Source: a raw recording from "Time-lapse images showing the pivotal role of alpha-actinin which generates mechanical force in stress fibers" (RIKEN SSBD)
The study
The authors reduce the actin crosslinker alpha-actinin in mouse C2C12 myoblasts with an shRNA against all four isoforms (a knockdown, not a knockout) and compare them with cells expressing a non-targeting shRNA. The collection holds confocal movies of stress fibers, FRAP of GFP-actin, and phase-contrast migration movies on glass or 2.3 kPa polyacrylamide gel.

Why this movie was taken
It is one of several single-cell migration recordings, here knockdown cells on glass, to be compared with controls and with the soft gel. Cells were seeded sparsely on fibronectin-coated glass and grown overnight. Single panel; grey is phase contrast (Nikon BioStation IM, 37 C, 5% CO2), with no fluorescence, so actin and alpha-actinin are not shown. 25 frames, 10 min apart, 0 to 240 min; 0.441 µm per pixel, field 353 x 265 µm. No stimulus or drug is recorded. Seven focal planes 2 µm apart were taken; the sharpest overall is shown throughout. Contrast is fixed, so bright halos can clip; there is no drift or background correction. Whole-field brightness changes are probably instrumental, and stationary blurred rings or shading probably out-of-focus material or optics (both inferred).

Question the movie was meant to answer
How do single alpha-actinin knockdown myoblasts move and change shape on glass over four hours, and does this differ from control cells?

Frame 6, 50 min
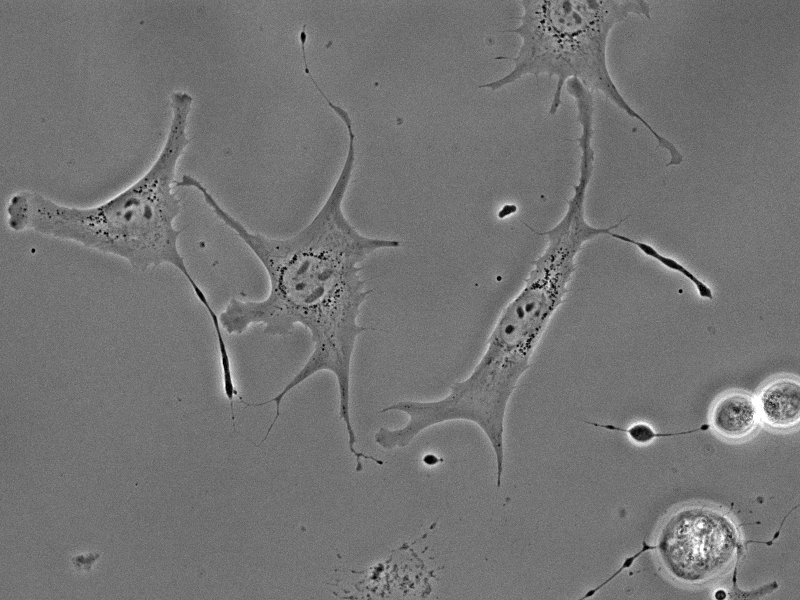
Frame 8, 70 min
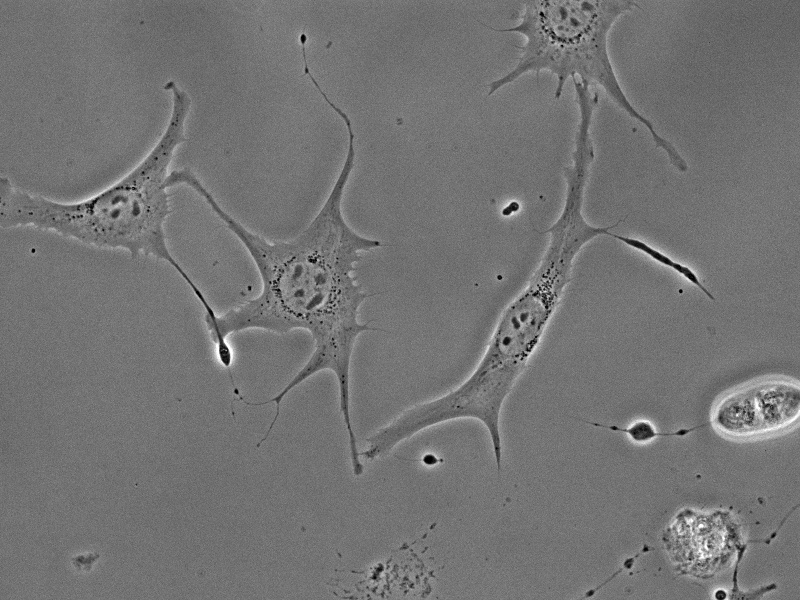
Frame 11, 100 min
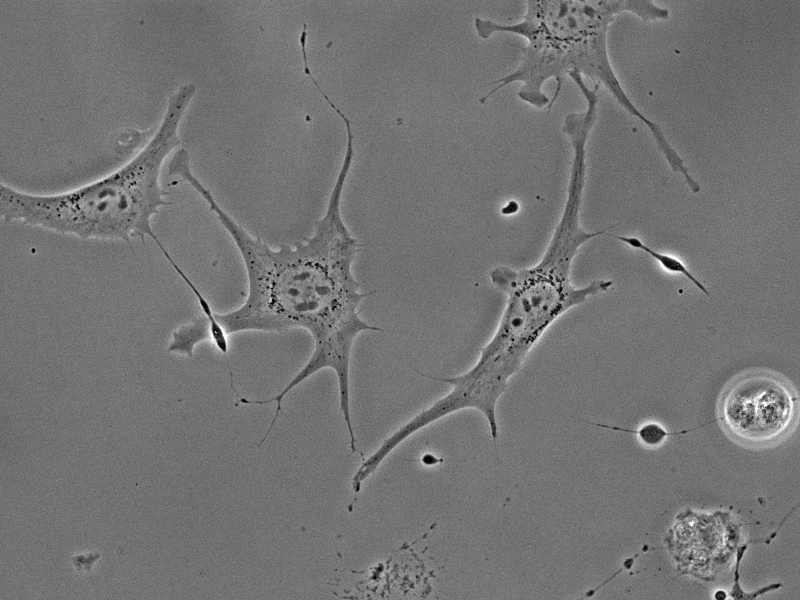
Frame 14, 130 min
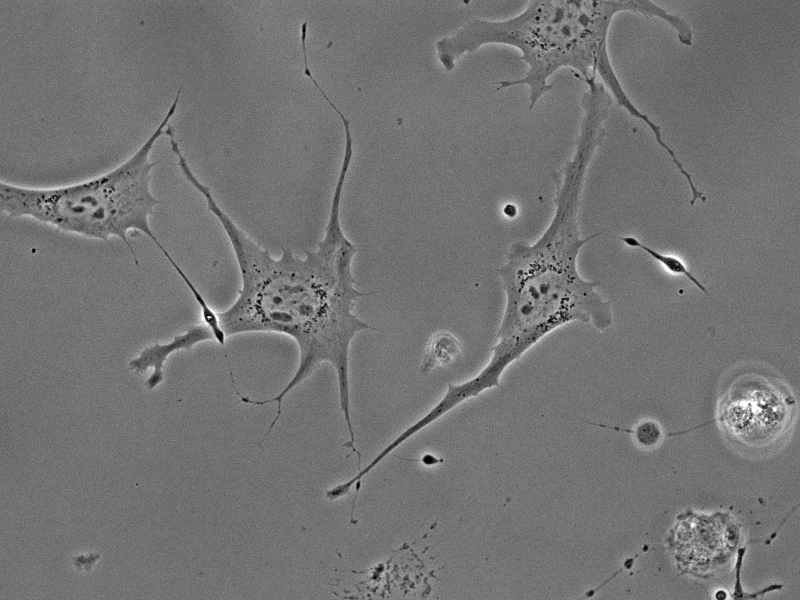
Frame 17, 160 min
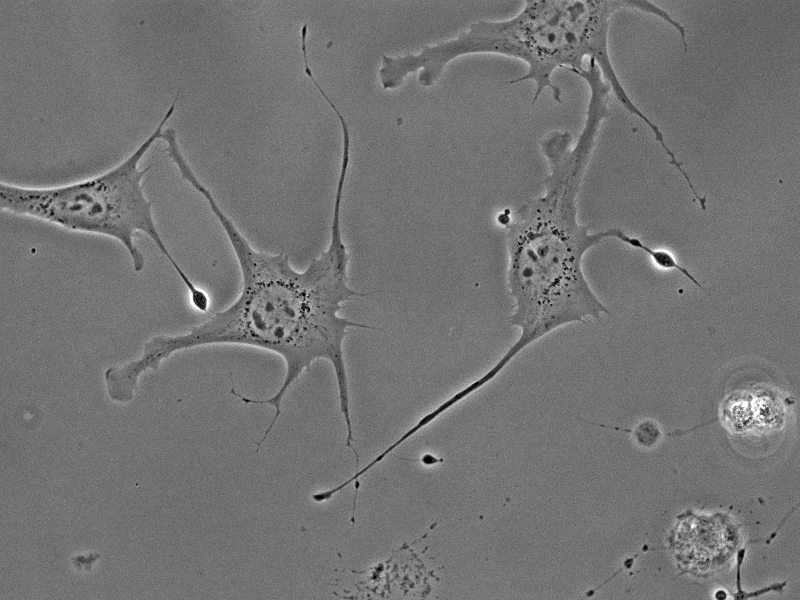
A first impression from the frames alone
The central cell's front appears to alternate between a broad fan and a ragged branched tip about once an hour. Seen: the lamella is broad near 50 min, narrow or ragged at 70-80, broad at 110-120, thin and ragged at 130-140, fan-shaped at 150-180, forked at 190-210, broader at 220-230 and branched again at 240. The spacing is roughly 50-60 min, and the tip gains ground over the series. The notes treat these as separate collapses. Inference: this could be a slow relaxation cycle in which actin sheet growth builds tension until adhesions yield, then restarts. Alpha-actinin loss could weaken adhesion reinforcement, but nothing here shows that. About four cycles at 10 min sampling is weak evidence for periodicity.

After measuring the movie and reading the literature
A cell's front changes shape without proven rhythm
One migrating muscle precursor cell's front changed between a fan and a narrow or branched tip in three clearly visible events, too few to show an hourly rhythm, and one of the control cells switched in the same way.

The tests that would settle this claim could not be run: faster and longer recording, adhesion or actin imaging, and a control-versus-knockdown comparison with enough cells. What follows concerns one process of one knockdown C2C12 myoblast.

The first reader saw its front alternate hourly between fan and ragged branch, and proposed a growth, tension and adhesion-failure cycle. The shape changes are there. On clear glass the tip is a fan at 110-120 min, thin at 140, a fan at 160-180, forked from 190, lobed and still branched at 220-230 and finely branched at 240. The apparent collapse at 70-80 min falls where the front passes a neighbour's tail that hides it. That leaves three unobstructed events and two intervals. At 140 the front narrows from 22 to 14 um; at 190 and 240 it becomes wide and branched together, so the events differ in kind.

Some measurements favour the reader. The events are 50 min apart. Tip advance is slowest at 140, 200 and 230-240 min, with a retreat only at 240. One of nine periodicity tests gives p = 0.02, though it changes to 0.08 or 0.66 in other windows. The tests are weak: a planted rhythm is found 22-83% of the time, depending on noise. I conclude that a rhythm is not demonstrated, not that it is absent.

Other cells argue for irregular behaviour. A second knockdown cell in this movie goes from fan to beaded thread. In knockdown movie 0203_2 two processes of one cell switch at different times. One control cell, in 0204_8, passes through strands, fans, fingers and lobes, so knockdown is not required. The other control movie keeps broad ruffling sheets instead, and knockdown 0203_6 keeps a lobed front. Overall, switching was seen in two of five other movies. None of six other measured processes showed a consistent hourly interval, although one of their 18 tests reached p = 0.02 at a 70-min peak.

Excerpting matters. The file shows one focal plane of seven, every 10 min. Drift, exposure and repeated frames do not explain the changes. Thin sheets lifting out of the plane shown could alter apparent width, and 10-min sampling could alias faster cycles; neither can be tested.

Repeated lamellipodium formation and collapse is known. The nearest paper opened, PMC3914813, describes it with irregular or near-regular timing and periods of about 12-18 min; fibroblast edge cycles are faster still (PMC4167701). Only an unproven 50-60 min interval would be new. The source paper could not be read.

Best reading: ordinary irregular protrusion, about 75% likely; mechanism untested.

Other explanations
1. A slow 50-60 min growth, tension and adhesion-yield cycle. For: 3 events 50 min apart, slowest advance near them, one p = 0.02. Against: events differ in kind; not stable across windows; 0 of 6 other processes consistent; net tip retreat at only 1 of 3 events (240). About 7%. Adhesion and tension were never imaged.
2. Knockdown-specific front instability. For: reduced traction and fluidised stress fibres reported in alpha-actinin-depleted cells; 1 of 2 control movies lacks the switching. Against: 1 control cell shows strong switching. About 8%; a difference in rate is untested.
3. Aliasing of faster edge cycles. Published cycles are about 1 min in fibroblasts and about 12 min in an epithelial edge model, at or below the sampling. Against: the 160-180 fan persists over three frames. About 10%; cannot be tested here.
4. Neighbour occlusion or contact. Seen at 60-90 min; explains the first of the claimed narrowings only.
5. Stage drift, focus or exposure. Rejected as the cause.

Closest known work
NEAREST: PMC3914813 (opened), Formation of Transient Lamellipodia. Same: repeated formation and collapse of lamellipodia, at irregular or near-regular intervals. Differs: a model fitted to epithelial edge data, period about 12 min (about 18 min with low contractility), amplitude 5-10 um, no alpha-actinin depletion. Left as new: only an unproven 50-60 min interval in one cell.
PMC4167701 (opened): fibroblast edge cycles on fibronectin (REF52 about 38 s out, 28 s back), blocked by MLCK inhibition. Far faster and smaller.
PMC11347286 (opened): alpha-actinin, stress-fibre force and adhesion stability, with C2C12 knockdown data; nothing on front periodicity in the passages read.
PMC5436877 (not opened; opening of abstract): model of protrusion/retraction and adhesion signalling.

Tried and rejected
- Dark-interior mask: misses pale fans at 160-180; its p values (0.06-0.95) are given little weight.
- Texture mask: little affected by threshold or erosion (correlations 0.96-1.0), but includes halo.
- 60-90 min not used: neighbour's tail hides the front; 90 min partial and dropped.
- Other processes: fixed regions; some outlines include debris or cut the front (main top cell 110-120; 0204_8 at 140 and 240). The visual comparison is not blinded.
- Not run: autocorrelation of tip advance; group test of switching rate (only 2 control movies); gel movies (not offered); adhesion, actin or myosin (not imaged).
- Correction to my first version: 0203_6 was counted as repeating the switching; it keeps a lobed front, so the count is 2 of 5, not 3 of 5.

